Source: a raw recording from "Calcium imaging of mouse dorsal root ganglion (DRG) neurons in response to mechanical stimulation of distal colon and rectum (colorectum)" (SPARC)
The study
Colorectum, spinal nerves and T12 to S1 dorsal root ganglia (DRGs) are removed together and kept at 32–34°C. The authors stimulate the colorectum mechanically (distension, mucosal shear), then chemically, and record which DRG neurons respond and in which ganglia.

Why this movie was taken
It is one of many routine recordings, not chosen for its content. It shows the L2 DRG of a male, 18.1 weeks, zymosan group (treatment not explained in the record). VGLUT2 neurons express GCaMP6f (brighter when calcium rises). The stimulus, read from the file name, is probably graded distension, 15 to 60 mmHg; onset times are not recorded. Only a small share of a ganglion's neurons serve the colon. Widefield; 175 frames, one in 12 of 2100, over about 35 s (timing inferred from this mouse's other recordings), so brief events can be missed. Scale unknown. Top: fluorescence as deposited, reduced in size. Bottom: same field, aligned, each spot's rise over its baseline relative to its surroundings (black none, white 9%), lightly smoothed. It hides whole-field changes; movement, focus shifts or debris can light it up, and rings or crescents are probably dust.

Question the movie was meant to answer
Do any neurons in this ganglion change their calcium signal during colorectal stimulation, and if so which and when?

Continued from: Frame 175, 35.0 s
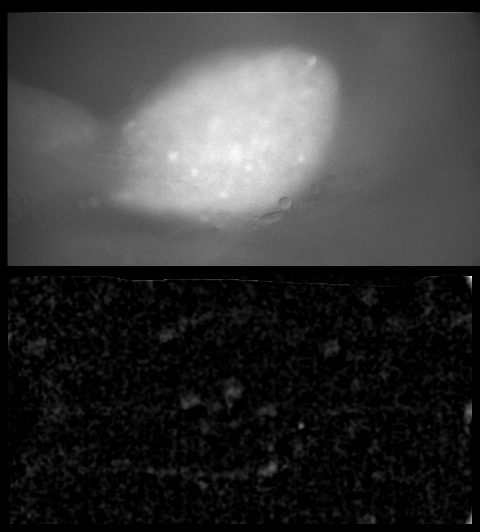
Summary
Sensory neurons in the L2 ganglion carry spikes from peripheral tissues to the spinal cord. Spikes that invade the soma open calcium channels, and GCaMP6f brightens until pumps and buffers clear the load. Here eight somata showed convincing calcium elevation and at least two more a weaker or briefer one, while most of the ganglion stayed quiet. Two lower-central neurons were already raised at 0.0 s; one faded slowly from about 4.4 s, the other from about 15 s to baseline by 21 s. A small soma beside them fired a brief burst near 1.2 s, fell silent by 6 s, and was strong again from 17.7 to about 27 s. One near the upper pole peaked near 4.0 s. A touching doublet was clearly raised from about 13 s, peaked at 14.5 s and had lost more than half its rise by 16.3 s. The edge soma rose in steps from about 10.5 s, fell by 17.3 s, stayed raised from 19.1 to about 30 s, then declined and was still partly raised at 35.0 s. A neuron near the former pair fired at 26–28 s and a lower-margin neuron near 30 s. The small soma halved its first burst in about a second, so its later plateau of nearly 10 s suggests sustained spiking.

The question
The movie answers this partly. Some neurons do change their calcium signal, and most of the rises match spots in the raw fluorescence. Whether colorectal stimulation drove them is not settled. Stimulus times are unrecorded, but the ganglion's movement offers a clue. It slides slightly from about 6 s, strongly at about 13.5–17 s and 19–23.7 s, and slips back once more near 30 s. Two other distension recordings of this ganglion slide on nearly the same schedule, also between 25 and 30 s, and a shear recording does not. That fits four pressure steps of about 5 s, as in related work [PMC6513768]. On this inferred timing, four somata were active before the first step, so some activity is probably spontaneous. The small soma's long rise began at a release and outlasted the next. The doublet rose during the second step only. The edge soma is the best candidate: it rose through the second and third steps, dipped between them and declined after the last. However, it began before the second step, stayed raised after the third, and gained some apparent brightness from the shift. A soma at the same place also fired for about 12 s in the shear recording, without movement, and none lit up clearly there in the other two distension recordings, although focus differed. No neuron followed every step. L2 is also at or beyond the edge of the reported colonic supply [PMC6288476, PMC11263295]. The sampling could miss brief events, and whole-field changes are hidden.

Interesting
1. The ganglion's movement may serve as a stimulus record. Its repeated schedule across distension recordings and absence in shear make me fairly confident that it follows pressure, but the pressure at each step is unknown. Whether the pull itself excites neurons is open. Recording pressure alongside position, and tugging the nerve without distension, would test both.

2. The doublet's lobes rose nearly together, peaked together and fell together. They could share input or be coupled; in other work, gap junctions involving satellite glia linked mouse DRG neurons, more so after injury or inflammation [PMC9916822]. Confidence is low because scattered light could mimic it. Faster confocal imaging, with and without gap-junction blockers, would help.

3. Some neurons were raised for only one to a few seconds, others for ten or more, and the small and edge somata at least twice each. These could be different firing patterns, adapting and sustained, or zymosan-related spontaneous activity. I am fairly sure the time courses differ, but not why. Repeated timed distensions, unstimulated periods, untreated controls and colon retrograde tracing would separate these.

